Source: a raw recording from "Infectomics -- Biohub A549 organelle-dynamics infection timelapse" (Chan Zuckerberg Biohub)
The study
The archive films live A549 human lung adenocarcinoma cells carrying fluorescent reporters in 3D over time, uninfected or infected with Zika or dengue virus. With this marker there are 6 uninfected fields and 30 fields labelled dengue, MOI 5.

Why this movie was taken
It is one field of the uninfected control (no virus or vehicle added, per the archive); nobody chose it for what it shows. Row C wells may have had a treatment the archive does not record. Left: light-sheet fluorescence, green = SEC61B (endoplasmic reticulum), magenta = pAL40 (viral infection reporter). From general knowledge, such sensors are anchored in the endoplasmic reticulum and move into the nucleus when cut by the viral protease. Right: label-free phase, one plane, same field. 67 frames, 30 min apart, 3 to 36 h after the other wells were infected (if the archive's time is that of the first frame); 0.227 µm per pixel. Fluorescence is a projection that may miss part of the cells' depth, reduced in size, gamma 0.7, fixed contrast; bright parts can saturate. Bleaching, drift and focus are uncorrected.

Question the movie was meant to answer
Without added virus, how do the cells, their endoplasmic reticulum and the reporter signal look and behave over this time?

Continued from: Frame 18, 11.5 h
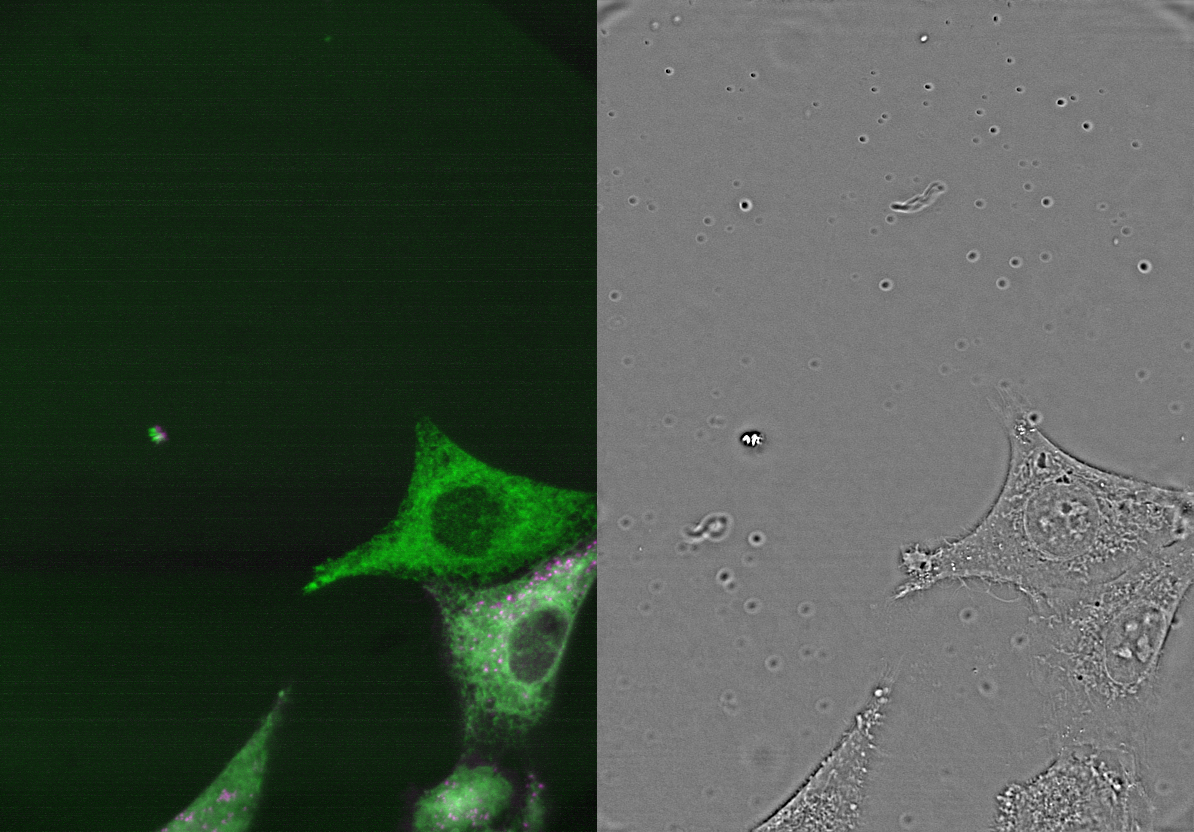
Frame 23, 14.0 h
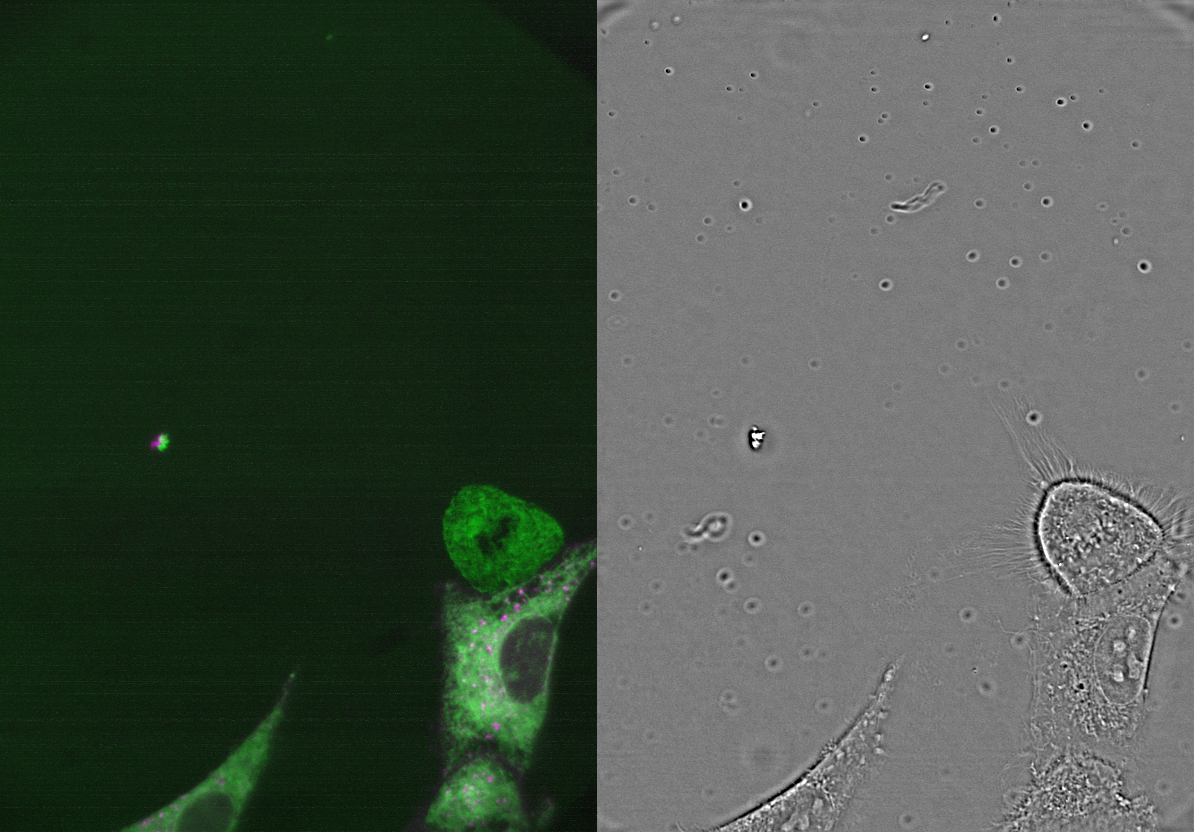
The upper cell has probably entered mitosis. Between 13.5 and 14.0 h it draws in all its arms and rounds into a compact, refractile body, ringed by retraction fibres that mark its former outline. Before this, it calms at its edges: ruffles fade, the long arm loses its bright ER tip, and the nucleus moves back from that arm. SEC61B strands cross the nucleus at 13.0 h, possibly envelope folds. By 14.0 h the clear nuclear oval has become a smaller, irregular ER-poor zone, as expected if the envelope has broken down and ER is excluded from chromosomes and spindle. Without a DNA marker, contraction or early death remains possible, but the smooth edge without blebs, and the likeness to the lower left cell's rounding, favour mitosis.

The pAL40-positive cell below stays flat, and its puncta, clustered at the shared border at 12.0 h, spread back through the cytoplasm. The lower left daughter's nucleus shows again at the edge of view; both nuclei remain dark, so sensor cleavage still has no support. That daughter's tip re-extends by about 3 µm, so its recession was not sustained.

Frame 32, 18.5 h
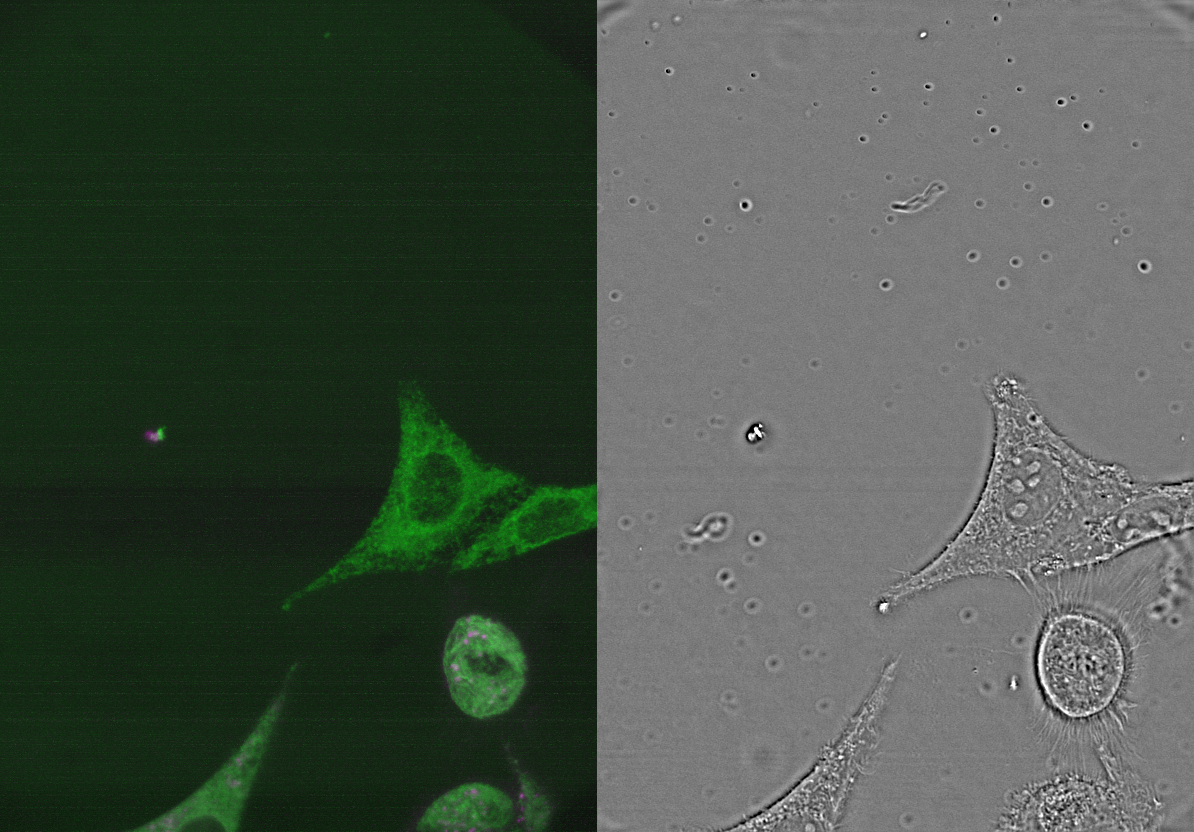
The upper cell has divided, which settles the earlier question in favour of mitosis. By 14.5 h two flattening SEC61B-only cells already occupy its place, so rounding, division and the start of respreading all fit within an hour. By 15.0 h each has a clear envelope ring, showing that the nuclei have re-formed. The split itself is not captured, but a returning neighbour is a less likely source for the second cell. The fully visible daughter respreads fast, its upper arm following the direction of the mother's retraction fibres, which keep adhesion sites and guide daughters in other cells (PMC7614879). It then slows, lengthening a lower arm while its nucleus enlarges and its ER opens into a looser network. Dimmer SEC61B fits this flattening, although bleaching could contribute. The daughters' borders close together by 18.0 h.

Between 18.0 and 18.5 h the pAL40-positive cell below rounds up in the same way, with smooth edges, retraction fibres and an irregular ER-poor centre replacing its nuclear oval. It has probably entered mitosis too. Its nucleus was dark until then; with the envelope probably open, nuclear pAL40 cannot report cleavage for now.

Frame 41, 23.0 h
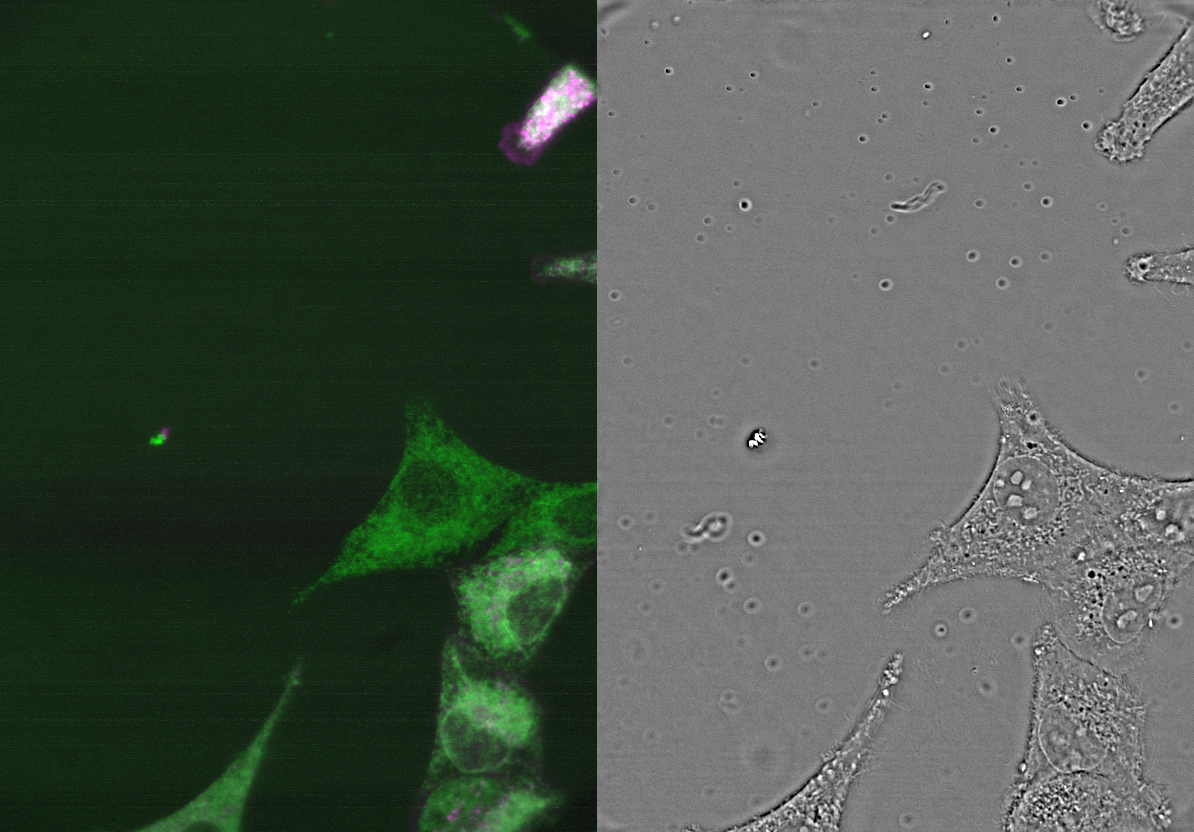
The pAL40-positive cell has completed mitosis, confirming the earlier reading. By 19.0 h two flattening daughters replace it, both carrying ER and pAL40 puncta, so each inherited part of these pools. Continuous SEC61B rings surround both nuclei by 20.0 h, showing that ER membrane has rebuilt the envelopes. Neither new nucleus then gains clear pAL40, so even after the envelope opened there is no sign of cleaved sensor. The ER first lies mainly on the sides facing away from the sister. In the lower daughter it swings around the nucleus by 23.0 h, perhaps as the centrosome and microtubules reorient. The upper daughter spreads against the SEC61B-only pair, whose larger nucleus shows prominent nucleoli.

A cell with very strong pAL40 enters from 21.5 h and extends inward. Its tip carries pAL40 beyond SEC61B, again suggesting some sensor outside the ER. No nucleus is discernible in it, so its brightness probably reflects high expression but cannot show whether the sensor is cut.

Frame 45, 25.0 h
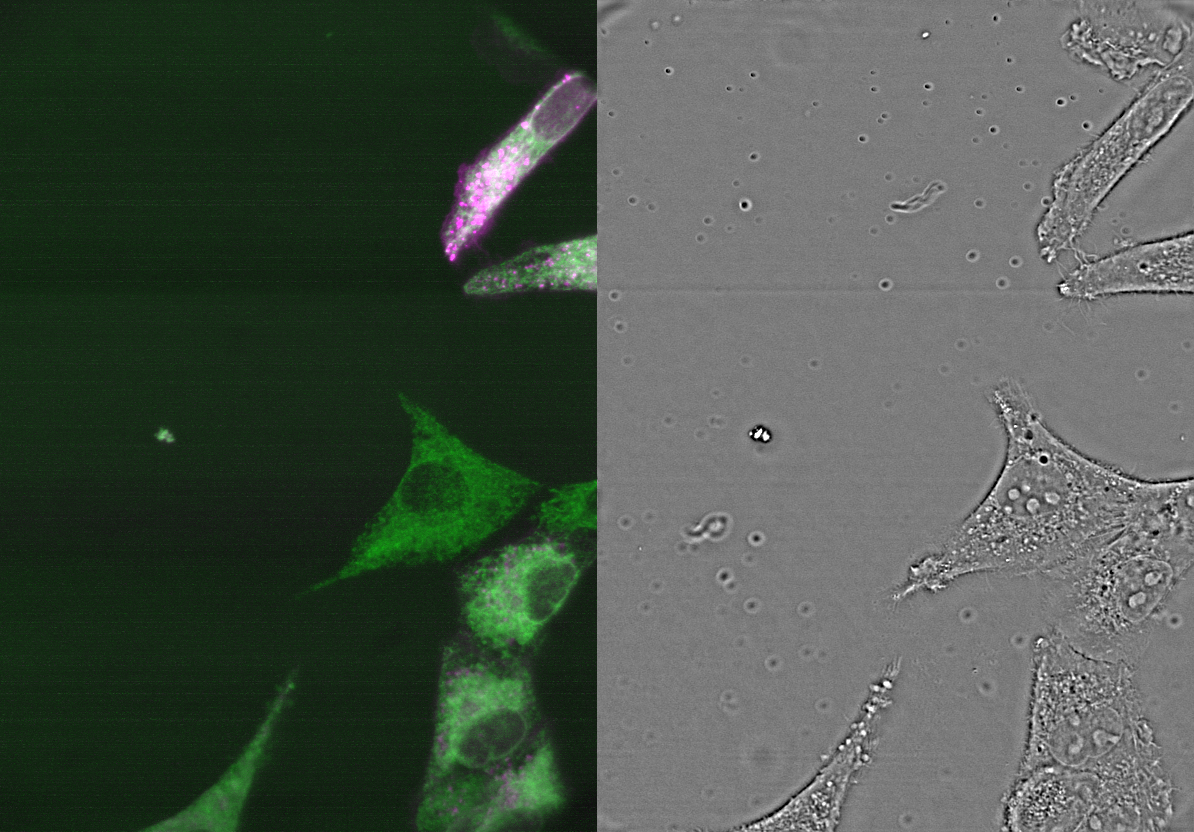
The very bright pAL40 cell crawls further in, and its nucleus finally comes into view at 24.0 to 24.5 h, inside a SEC61B envelope. The nucleus carries a faint pAL40 haze but stays far dimmer than the puncta-rich cytoplasm, arguing against extensive sensor cleavage. The haze could be cytoplasm above and below the nucleus in this projection, or a little nuclear sensor in a high expresser.

Its leading ruffle holds pAL40 without SEC61B until 24.5 h, as does the weaker ruffle of a second pAL40 cell advancing beside it. This again suggests some sensor outside the ER, perhaps at the plasma membrane. By 25.0 h, with the tips close and fine strands between them, the front ruffle has shrunk to a point, possibly contact inhibition.

The SEC61B-only sisters' ER draws back from their shared border, though phase shows the cells still adjoining. In the lower pAL40 daughter, ER now surrounds a more central nucleus.

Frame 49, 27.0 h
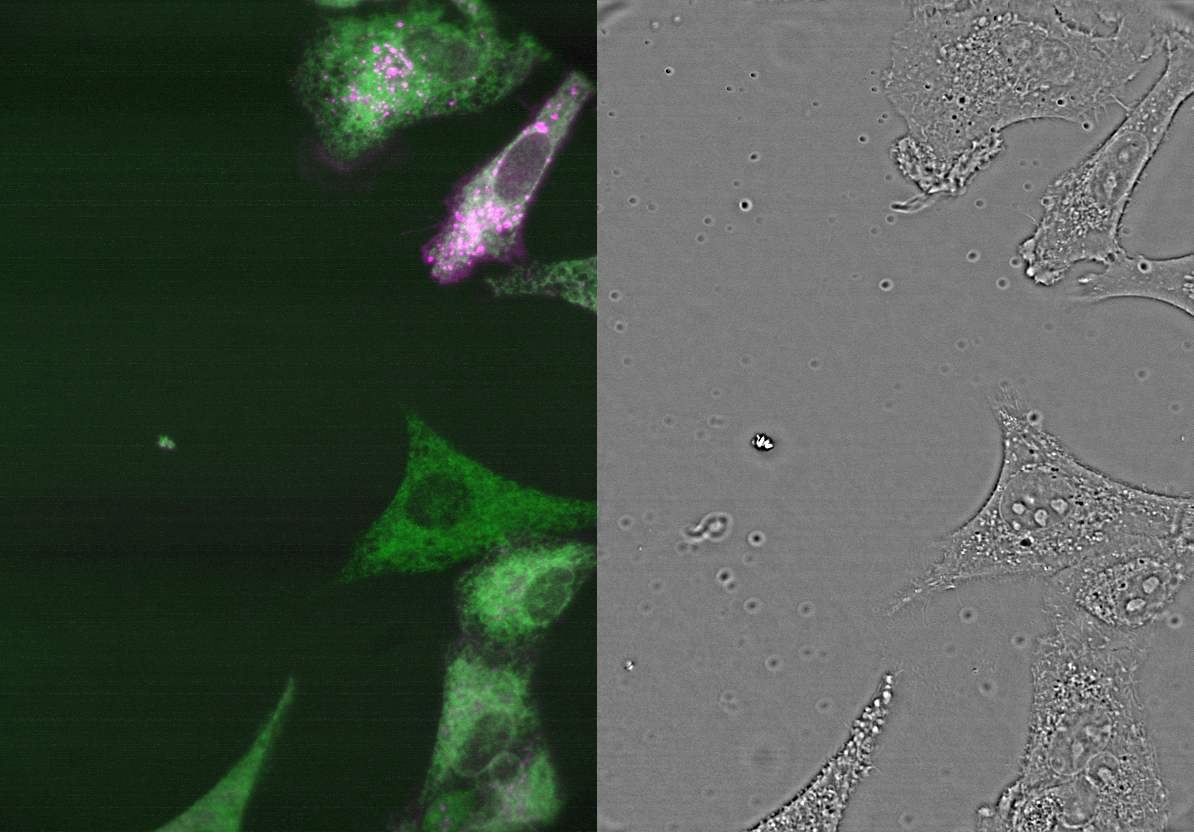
A new cell migrates in past the very bright pAL40 cell, led by a broad ruffle that turns from its leading side toward open ground below by 27.0 h. ER packs the lobe behind this front, but the ruffle holds only faint pAL40, as expected if actin drives the edge and ER follows. pAL40 puncta cluster near the nucleus, probably lysosomes or other vesicles around the centrosome. At 26.0 h a round vacuole excludes SEC61B but carries pAL40, possibly a macropinosome made from sensor-bearing plasma membrane.

The bright cell's halt was brief: by 26.0 h it sends a thin pAL40-rich, SEC61B-poor process to its neighbour, which broadens into a corner that puncta enter by 26.5 h. The neighbour's ER opens into a lace, consistent with thinning. The bright cell's nucleus moves forward with it and stays dimmer than its cytoplasm, so cleavage still lacks support.

The SEC61B-only sisters' ER closes the gap by 26.0 h. In the lower pAL40 daughter, a smaller envelope ring beside the nucleus may belong to an overlapping cell.

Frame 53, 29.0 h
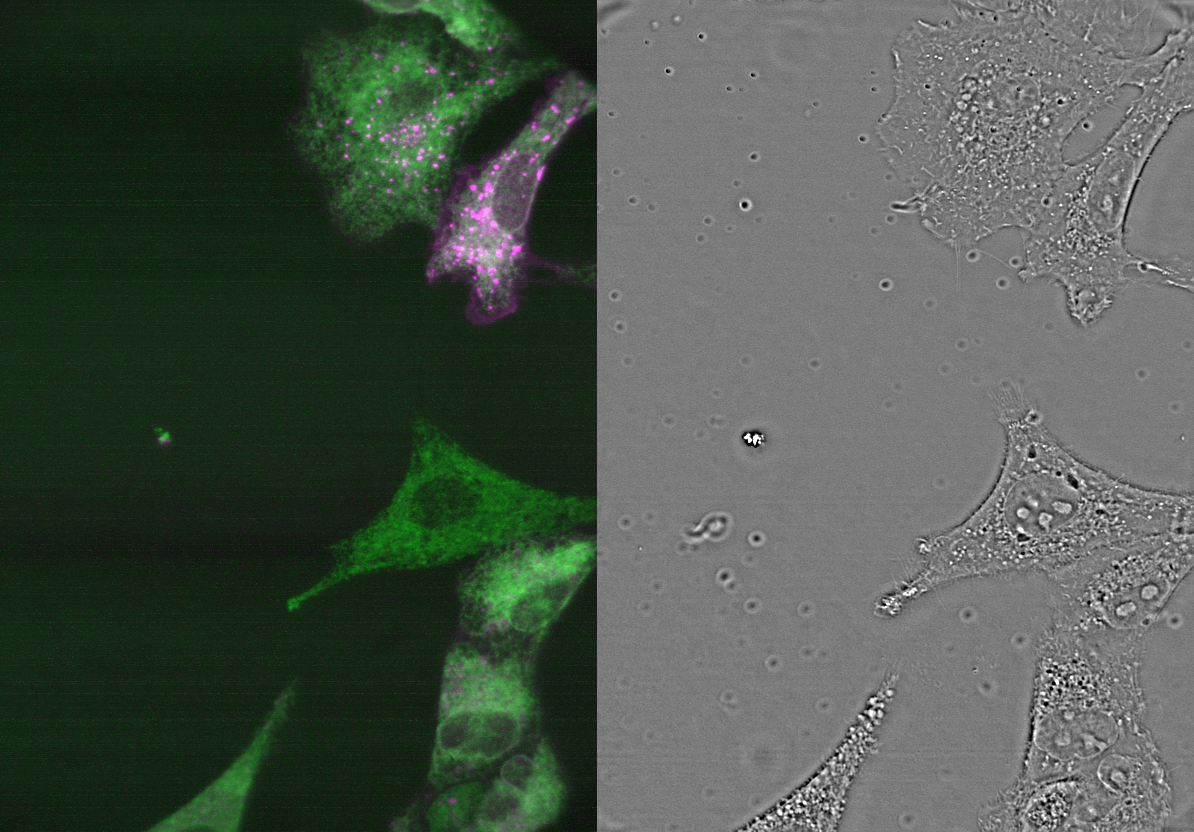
The newcomer trades migration for spreading. Its ruffle still leads at 27.5 h, but by 28.0 h it has given way to a broad, smooth margin and ER has filled the lobe behind it as a network. SEC61B then dims and looks lacier, as expected if the ER thins with the flattening cell. Its perinuclear pAL40 puncta scatter, possibly as vesicles move outward on microtubules or simply because the cell body widens.

The very bright pAL40 cell meets the newcomer's flank and turns toward open ground. A new lobe grows from 28.0 h with a pAL40-rich, SEC61B-poor rim, and ER and puncta follow into it. Its other neighbour withdraws, leaving thin pAL40-bearing strands. The nucleus stays dimmer than the cytoplasm, so there is still no sign of cleavage.

The SEC61B-only sister extends ER to a bright arm tip by 27.5 h, then stalls. In the lower pAL40 daughter, the small envelope ring separates from the main nucleus and contains a nucleolus-like body, supporting an overlapping cell.

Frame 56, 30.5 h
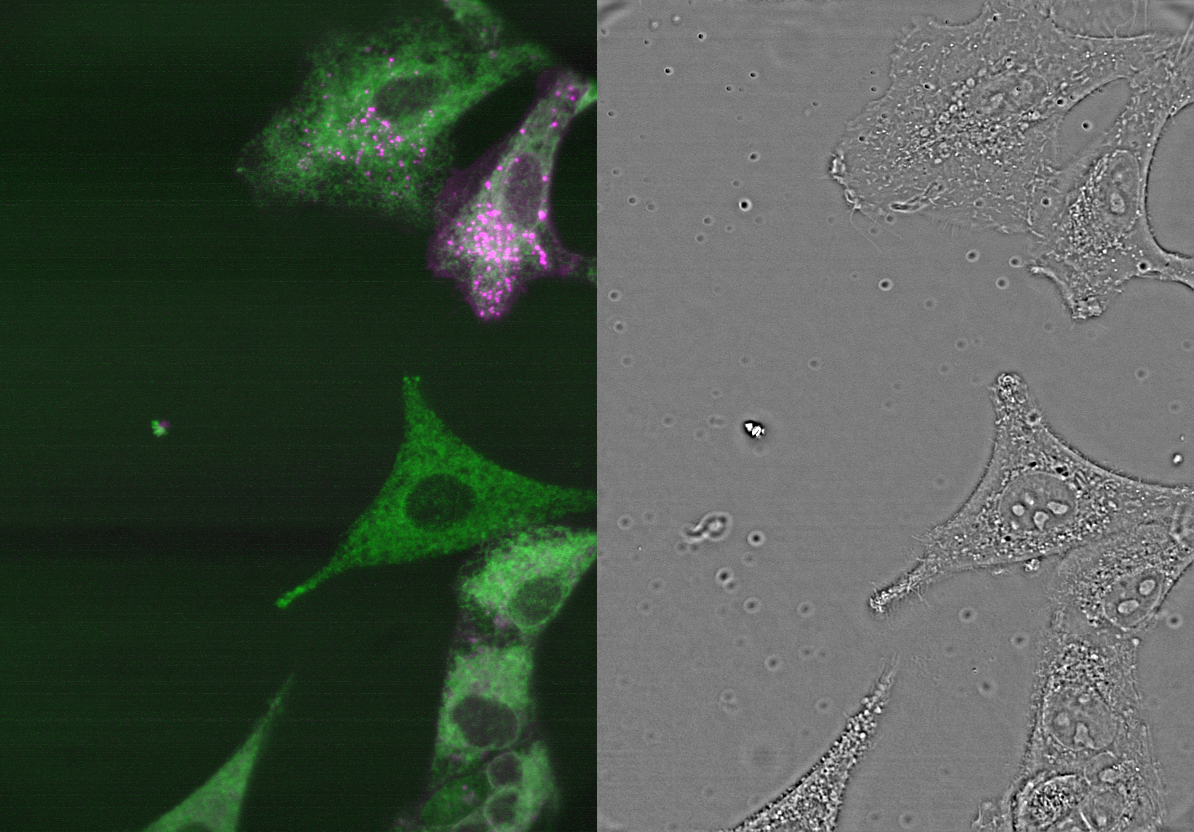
The newcomer repolarises instead of settling, so its switch to spreading was only a pause. A ruffle forms on its leading side by 29.5 h and swings toward open ground by 30.0 h, with faint pAL40 at its rim and ER filling the lobe behind. By 30.5 h the ruffle has collapsed and ER reaches the corner as a bright tip. A new ring-shaped vesicle edged by marker signal lies behind it, possibly a macropinosome from the folded ruffle.

The SEC61B-only sister pushes an arm upward: its ruffled end forms by 29.5 h, and ER concentrates at the tip by 30.0 h, again consistent with ER following actin-driven protrusion.

The very bright pAL40 cell's lobe stalls as its rim narrows and puncta move in, while its SEC61B-poor margin widens beside the newcomer. Its nucleus stays dimmer than its cytoplasm, so sensor cleavage remains unsupported. Beside the lower pAL40 daughter's main nucleus, two small envelope rings are now distinct, so the overlapping cell may have a lobed or fragmented nucleus, or there may be two cells.

